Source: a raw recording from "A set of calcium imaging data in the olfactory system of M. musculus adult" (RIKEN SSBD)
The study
The authors use in vivo two-photon GCaMP imaging of sensory neuron cell bodies, their axon terminals in olfactory bulb glomeruli, and mitral/tufted cells, to compare activity during nasal airflow and during odors at several dilutions.

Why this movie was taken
It is one trial of a series; a companion trial uses amyl acetate. Here the stimulus is increased nasal airflow (rates unknown) under artificial sniffing, one cycle per 0.6 s (inferred). The glomerular layer is filmed; signal from mitral/tufted dendrites is inferred; GCaMP variant and genotype are not given. Both panels show the same 453 x 24 µm strip (0.66 µm per pixel). Top: gray fluorescence, fixed contrast, lightly smoothed. Bottom: dF/F against the 36-41 s mean, blurred 4 µm: black no change, red +30%, yellow +80%, white +150% or more, blue -25%, cyan -50%. 272 frames, 0.103 s apart (about six per sniff), each the mean of 3 scans, cover 36.0-63.8 s of a 70 s recording. Stimulus onset is not recorded; about 43 s is inferred from other trials, and the end is unknown. No motion or bleaching correction, so drift can mimic change; detector offset is not subtracted. It may be uneventful.

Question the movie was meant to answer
Does glomerular fluorescence change when nasal airflow is increased, and if so where, when and in which direction?

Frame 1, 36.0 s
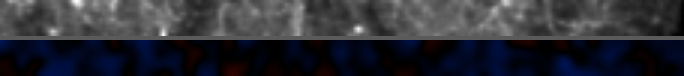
The glomerular layer of the olfactory bulb is where sensory axons from the nose contact the apical tufts of mitral and tufted cells, each glomerulus collecting input from neurons that share one odorant receptor. GCaMP here probably sits in the mitral/tufted dendrites, so its brightness follows their calcium. In this strip, broad patches of textured neuropil separated by darker gaps probably are slices through several neighbouring glomeruli, and the few compact bright spots could be small processes or cell bodies; 24 µm is too narrow to outline a whole glomerulus.

In other work, many olfactory sensory neurons respond to air pressure as well as odor, so inhaled air alone can drive glutamate release onto the tufts. Periglomerular and short-axon cells, recruited by the same input, can inhibit them. Stronger airflow could therefore raise calcium in some glomeruli and lower it in others, and this trial tests that.

For now the dendrites are at rest under regular artificial sniffing, before the inferred onset. Much of the strip lies slightly below its own 36-41 s mean, with a few small spots slightly above. No whole glomerulus stands out, so this is probably noise or one sniff phase rather than a response.

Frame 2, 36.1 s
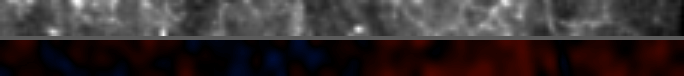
The dendritic tufts are still in their resting, sniff-paced state, and no response can be claimed. Within 0.1 s, neuropil across the half of the strip that ends at the dark margin went from slightly below its mean to slightly above it, a swing of about 6-7% on average. The other half stayed mixed, with a few patches still below.

The rise covers what are probably several neighbouring glomeruli and a darker gap within that half, rather than stopping at one glomerulus. It does stop before the dim tissue in the middle of the strip, which stays at its mean. A cause shared by several glomeruli therefore fits better than one receptor's input. Each inhalation may briefly drive many tufts together, and in other work most tufted and some mitral cells follow the sniff cycle in their calcium [PMC7378796]. A small shift in tissue depth with heartbeat or breathing, or frame-to-frame noise, would look similar. Sniff-locked calcium should return about every six frames; a single step cannot show that. The earlier reading of noise or one sniff phase still stands.

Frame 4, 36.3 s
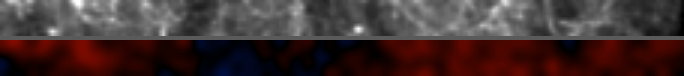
The tufts are probably partway through the calcium rise that follows one inhalation, still at baseline before the inferred onset. The half toward the dark margin, already above its mean, gained a little more within 0.1 s and then levelled off at about 6-9%. The neuropil at the opposite end climbed later, over two successive frames, to about 6% above its mean on average and 10-15% in its most active patches. Between them, one patch of textured neuropil, probably a glomerulus, stayed slightly below.

A rise that builds over several frames makes frame-to-frame noise a weaker explanation, and the patch left out means the shared drive suggested earlier does not reach all tufts equally. In other work, glomeruli differ in how strongly and when within a sniff they are driven, because their receptors and local inhibition differ. That could explain the staggered timing here. Bright spots and thin processes hold their positions, which argues against sideways motion, but a slight change in depth or tilt remains possible. Decay and return with the next sniff would support the inhalation reading.

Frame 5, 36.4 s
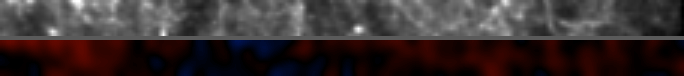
The tufts toward the dark margin are probably past the peak of this small rise, and calcium is being cleared from their dendrites as the drive from the inhalation ends. Across that half, the signal lost roughly half of its excess within 0.1 s and now sits just above its mean. The opposite end, which rose later, has faded less, so the stagger seen on the way up is kept on the way down. The neuropil between them is still slightly below its mean, though the exact low spots have shifted, as noise would make them do.

A rise and fall within about 0.3 s fits one sniff cycle. The fall is quick, however, for GCaMP, which in other work usually takes a few hundred milliseconds to decay. It is also strong in the dim, sparsely labelled tissue at the margin, where few dendrites could produce it. Both points keep a slight change in depth in play. Return at the next sniff remains the test.

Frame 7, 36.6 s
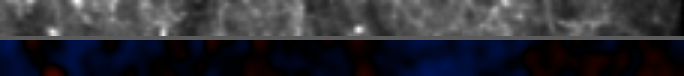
The dendritic tufts have probably reached the trough between two inhalations, still before the inferred onset. The half toward the dark margin went from slightly above its mean to slightly below within 0.1 s. The opposite end followed one frame later, as the tissue nearest the margin edged back up, so the stagger persists. The strip is mostly just below its mean again, much as it was about 0.6 s ago. That matches one sniff cycle, but a single cycle does not establish a rhythm.

Dipping below the mean need not signal inhibition, because that mean averages peaks and troughs of many sniffs. The swing is modest, about 12% from peak to trough over 0.2-0.3 s, of which no more than about 7% came in one frame. Small, brief inhalation-linked calcium signals could produce that with a fast GCaMP, although the variant is unknown. Breathing- or heartbeat-linked tissue tilt could also pass along the strip with a lag, but the middle patch barely changed. Repetition at the sniff interval would favour inhalation drive.

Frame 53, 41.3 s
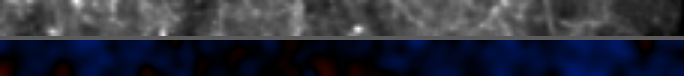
The dendritic tufts are still at their sniff-paced baseline, with no lasting change after nearly 5 s and the inferred airflow onset still ahead. Most of the strip is again slightly below its mean, much as at 36.6 s, and the textured neuropil, bright spots and gaps keep their places.

The small rise keeps returning about every 0.6 s, the sniff interval, so sniff-locked drive is now the best explanation and random noise is a poor one. In the latest cycle the half toward the dark margin brightened first, around 40.9-41.0 s, and the opposite end about 0.1 s later, before both fell. The neuropil between them, probably one glomerulus, was raised at 40.7-40.8 s while its neighbours were low, so it looks out of step rather than undriven, as I first suggested.

Glomeruli driven at different sniff phases could produce this. In that half the ripple is strongest in the brighter processes, while the dim tissue in mid-strip hardly ripples and sideways movement stays well below a micrometre. Tissue tilt is therefore less likely, though a small depth change cannot be excluded. The ripple, about 4-9% either way in most neuropil and up to about 15% in single patches, is what any airflow response must exceed.

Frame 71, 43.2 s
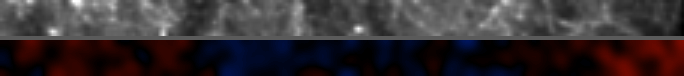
The tufts cannot yet be said to respond to stronger airflow, although this frame falls near the inferred onset. Tissue at both ends rose above its mean within 0.1 s, having been below it just before, while the probable glomerulus between them stayed slightly low. That glomerulus was raised at 42.6 s while the half toward the dark margin was low, so it is again out of step with its neighbours.

The rise is only about 4% at the end away from the margin and 4-9% near the margin, all within the resting ripple. Neuropil between the margin and the middle has only climbed back to its mean. Tissue near the margin barely joined the weak rise at 42.8-42.9 s, and this time both ends rose in the same frame, instead of the far end lagging by about 0.1 s.

The step near the margin, about 10% or slightly more, could be the first sign of stronger inhalation or simply the next resting pulse after a deep trough. One frame cannot separate them. A response should outgrow the ripple, outlast the sniff cycle and follow glomerular borders.

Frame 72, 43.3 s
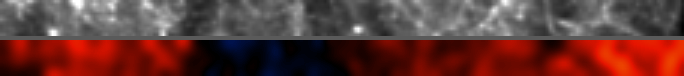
The tufts at both ends of the strip are now probably responding to stronger airflow, with calcium rising well beyond the resting ripple. The small rise at 43.2 s kept growing: within 0.1 s the end away from the dark margin reached about 17-20% above its mean, and tissue near the margin about 25-30%, with patches near 40%. The neuropil between the margin and the middle joined more weakly, at about 13%. The probable glomerulus in the middle stayed slightly low.

The far end's rise stops sharply at the dark gap bordering that glomerulus, as expected if glomeruli with different receptors differ in airflow drive. Stronger inhalation would release more glutamate from sensory axons, while the middle glomerulus may be weakly driven, inhibited or simply later in the sniff.

Processes and bright spots hold their places as the neuropil brightens, so tissue tilt is a weak explanation. A depth shift could still contribute near the dim margin, and one frame cannot show persistence.

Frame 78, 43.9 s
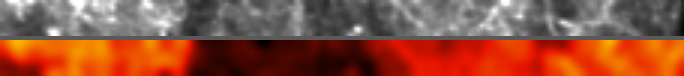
The tufts at both ends are now holding a raised calcium level through a whole sniff cycle, probably because stronger airflow makes each inhalation release more sensory glutamate. The brightest neuropil at the end away from the dark margin climbed to about 50% above its mean by 43.5 s and has stayed near 50-55%. The half toward the margin also peaked at 43.4-43.5 s, sagged to about 20-25% around 43.7 s, then rose again by 43.9 s. That spacing suggests sniff-locked drive riding on a sustained increase. The other end ripples less, perhaps because its input or dendritic calcium outlasts each inhalation.

The middle glomerulus has also risen, to about 8% above its mean and without its usual dip. That is small but above its resting ripple of about 5%, so it looks weakly driven, rather than inhibited or merely late, as I had allowed. Sharp borders on both its sides and steady processes fit glomerulus-specific input better than tissue movement, though a depth shift may still contribute near the dim margin.

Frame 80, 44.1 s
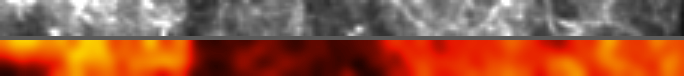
The tufts at both ends keep their raised calcium, so the response to stronger airflow still appears sustained. At the end away from the dark margin, the strongest neuropil crept up over two frames from about 55% to perhaps 65-70% above its mean. Continued glutamate release with each inhalation, added before dendritic calcium has cleared, could produce that gradual gain.

Toward the margin, the most active patches peaked at 44.0 s and are level or slightly lower, near 50%, while the neuropil closer to the middle gained a little, so that half became more even.

The far end is not one uniform responder: a dim corner at its outer edge responds only weakly and slipped from about 16% to 10% as adjacent neuropil rose. It may be tissue outside the driven glomerulus, with part of its signal scattered from its neighbour. That weak and differently timed signal argues against a depth shift as the common cause. The middle glomerulus edged up from about 8% to 13%, now clearly beyond its resting ripple, so it too is driven, but weakly.

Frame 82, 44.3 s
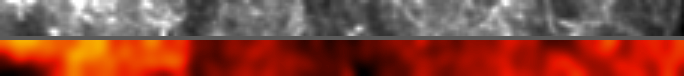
The tufts in the half toward the dark margin are now probably between inhalations, losing calcium as sensory drive pauses. Over two frames their neuropil fell from about 35-45% to roughly 20% above its mean nearer the middle, and to about 25-30% near the margin. The last sag came around 43.7 s, one sniff earlier, so the sniff-locked reading is stronger. The trough is deep, but it stays well above rest, so the increase in this half combines a raised floor with large pulses of similar size.

The end away from the margin slipped less in proportion, its strongest neuropil still at about 55-65%, and kept its edge at the dark gap. Its tufts probably receive longer input or clear calcium more slowly.

The middle glomerulus rose to about 17% as its neighbours fell, repeating its out-of-step behaviour at rest on top of its weak response; a later sniff phase could explain this. The falls follow the resting sniff rhythm and processes hold their places, so sniff-locked calcium explains them better than tissue tilt.

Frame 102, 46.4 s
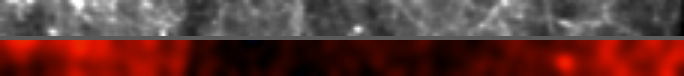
The airflow response is waning in all driven tufts. At the end away from the dark margin their calcium was about 55-65% above its mean at 44.3 s, but over the latest sniff it peaked near 40% and fell to about 20%. The drop exceeds one sniff's ripple, so the raised floor itself has declined, falling to half of its peak about 2 s after that peak. Sensory neurons may be adapting, their terminals may release less glutamate, or local inhibition may be growing; in other work, prolonged odor lowers glomerular responses mainly through weaker sensory input [PMC4585128]. Airflow may also have been reduced, since its end is unknown.

Toward the margin, two behaviours now separate. The neuropil nearer the middle is down to about 7%, close to its resting ripple. Tissue nearest the margin still pulses to about 30% at 45.8 s, falls to about 12% by 46.2 s and is rising again at 46.4 s, so it keeps strong sniff-locked pulses on a small raised floor.

The middle glomerulus averages about 10% over recent sniffs and is at its low phase, 3%, in this frame. The far end's sharp border remains, so bleaching is an unlikely cause.

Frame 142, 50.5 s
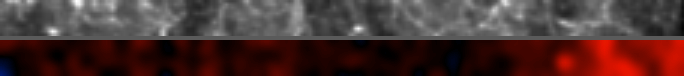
The tufts at the end away from the dark margin have lost most of their airflow response, and their calcium is close to its resting level. Through the latest sniff they reached only about 13% above the mean and then fell to about 4%, so a small excess of several percent remains on average. Most of the decline was over by about 47.5 s, so the strong part of their response was transient.

The neuropil between the middle and the margin is already back in its resting ripple and dips to its mean or just below. Nearest the margin, tufts still pulse to about 20%, with patches near 30%, and stay about 10% raised even in the troughs. If airflow is still high, glomeruli differ in how completely they adapt or are suppressed by local inhibition; if it has ended, the margin is recovering more slowly. Because that tissue is dim, a slow depth drift could also lift its baseline.

The middle glomerulus still averages about 7% above its mean, highest around 50.3-50.4 s when its neighbours are low, so it keeps both a weak response and its out-of-step rhythm.

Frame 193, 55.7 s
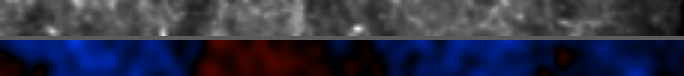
The tufts have just lost what remained of the airflow response, all along the strip's responding parts and within about one sniff. Tissue near the margin kept pulsing, still reaching 15-20% at 54.9 s; its next pulse reached only about 10% and it then dropped to just below its mean. The inner neuropil of that half and the end away from the margin, which had stayed near rest with small pulses, began falling at the same time. So sudden a loss, shared by glomeruli that had waned at different rates, fits the end of the airflow increase better than further adaptation, although no offset is recorded here. It also makes a steady upward depth drift an unlikely reason for the margin's late signal.

The end away from the margin starts this cycle near its mean and slides to about -7%, with patches near -10%. Reduced transmitter release or lingering local inhibition could lower its calcium, but this is still near the edge of the resting range. The middle glomerulus is about 4% above its mean, highest after the others have fallen, which rules out a uniform loss and keeps its out-of-step rhythm.

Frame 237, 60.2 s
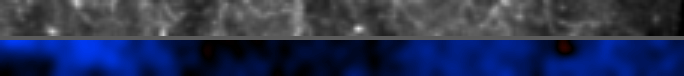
The tufts at the end away from the dark margin have fallen below their own rest. Their slide, begun at about 55.4 s, reached about -13 to -15% by 56.3 s, and they have stayed there for nearly 4 s. Across this sniff cycle their strongest neuropil stays about 18-22% below its mean, where resting tufts rose and fell around it. This strengthens the suppression I called uncertain at 55.7 s. The low zone ends near the dark gap that bordered the airflow response, and the dim outer corner that barely joined that response stays nearer its mean.

The inner neuropil toward the margin, the other transient responder, is also low, at about -8 to -17%, and tissue nearest the margin less so. The glomeruli that responded are therefore the ones undershooting, through weaker sensory release, lingering inhibition or adapted sensory neurons. In other work, mitral/tufted calcium suppression nearly always accompanies a fall in glutamate input [PMC8059884], which favours weaker release.

The sniff ripple is also weaker at the far end, and tissue near the margin falls to about -10% and misses a clear recovery in this cycle. The middle glomerulus is flat, about 3% below its mean. Bleaching or slow drift can explain only about that much of the general loss.

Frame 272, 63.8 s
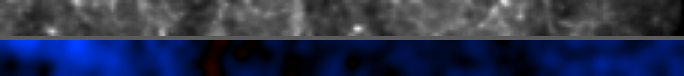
The tufts at the end away from the dark margin are still below their resting calcium, 3.6 s after the previous view. Across the latest sniff their strongest neuropil ranges from about -14 to -21%, still bounded near the dark gap. It shows no clear recovery, so depleted release, lasting inhibition or sensory adaptation remain possible. The whole half toward the margin is low too, about -10% on average, so the undershoot is not confined to the far end. The middle glomerulus, within about 3% of its mean, limits what bleaching could explain; a slow depth drift may add to the loss near the margin.

The sniff rhythm itself survives. The inner tissue toward the margin falls from about -6% to -13% at 63.6 s, then recovers to about -5% by the end, while the middle glomerulus briefly rises to about 2% above its mean at that trough. Its out-of-step rhythm is therefore not lost, and the missing pulse near 60.2 s was temporary, although the far end's ripple remains smaller than at rest. The far end is least depressed 0.1-0.2 s after the margin, echoing the resting stagger.

Overall, increased airflow probably raised calcium strongly at both ends from about 43.3 s and weakly in the middle, and was followed by an undershoot in the strong responders.

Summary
Sensory axons excite mitral/tufted tufts within each glomerulus, and GCaMP probably reports the tufts' calcium. From 36.0 to about 43.2 s the tufts showed only a ripple of about 4-9% either way, repeating every 0.60 s with the artificial sniff. From 43.3 s, both ends of the strip rose within a few frames. The strongest neuropil at the end away from the dark margin reached about 65-70% near 44.1 s; tissue near the margin pulsed with the sniffs to about 50%, and the neuropil between it and the middle to about 35%. The middle glomerulus rose weakly, to about 10% on average and 17% at most.

The responses then shrank at different rates. The far end fell to half of its peak by about 46.1 s and to within 10-12% of rest by about 48 s; the neuropil between middle and margin was back in its ripple by about 47 s; tissue near the margin kept pulsing to about 20%, and at times over 25%, until 55 s. Between about 55.0 and 56.3 s all of them dropped together. The far end then stayed about 15% below its mean (about 20% in its strongest neuropil) to 63.8 s, and the half toward the margin about 5-14% below. The rise thus probably reflects stronger sensory drive that adapted to different extents, and the shared drop probably marks the end of the airflow increase, about 12 s after onset. The companion amyl acetate trial of the same field starts and stops its response at nearly the same times, which supports both.

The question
Largely answered for this trial. Fluorescence changes in both directions, and by location. It rises at both ends from 43.3 s, and weakly in the middle glomerulus. It wanes by about 46-48 s except near the margin, and falls below rest in the strong responders from about 55.4 s. Sharp borders, sideways movement well below a micrometre, processes that brighten in place and the near-constant middle favour glomerulus-specific responses over bleaching or tissue motion. In the companion odor trial the same far end shows almost no undershoot, about 4% at most, so elapsed time alone does not explain it. A small depth change remains possible, chiefly near the dim margin. Stimulus times are unrecorded, this is a single airflow trial, and the tissue source is inferred, so airflow as the cause and about 55.3 s as its end are probable rather than shown.

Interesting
1. The strong responders undershoot and stay low for over 8 s, most at the far end, while the middle glomerulus stays within about 3% of its mean. Adapted sensory neurons, depleted release or inhibition left uncovered when drive falls could explain it. In other work, mitral/tufted calcium suppression nearly always accompanies reduced glutamate input [PMC8059884]. I am fairly sure of the drop, unsure of the cause. Imaging axon terminals and tufts together, with a recorded airflow offset and GABA-B block, would help separate these.

2. The middle glomerulus rises when its neighbours are low, roughly half a sniff out of step, at rest, during the stimulus and late in the movie; the companion trial shows the same timing at rest. It may be driven at a different sniff phase, or inhibited by its neighbours; tufted and mitral cells also prefer different phases [PMC7378796]. I am fairly confident of the rhythm, much less of its cause. Changing the sniff rate and adding a calcium-insensitive reference fluorophore would test it.

3. Glomeruli adapt differently: the far end lost most of its large response within about 4 s, while tissue near the margin kept pulsing for the whole 12 s. They may differ in sensory adaptation, presynaptic inhibition or the mix of mitral and tufted dendrites. Confidence is high for the difference, low for the cause. Glutamate sensors with cell-type-specific GCaMP could test it.

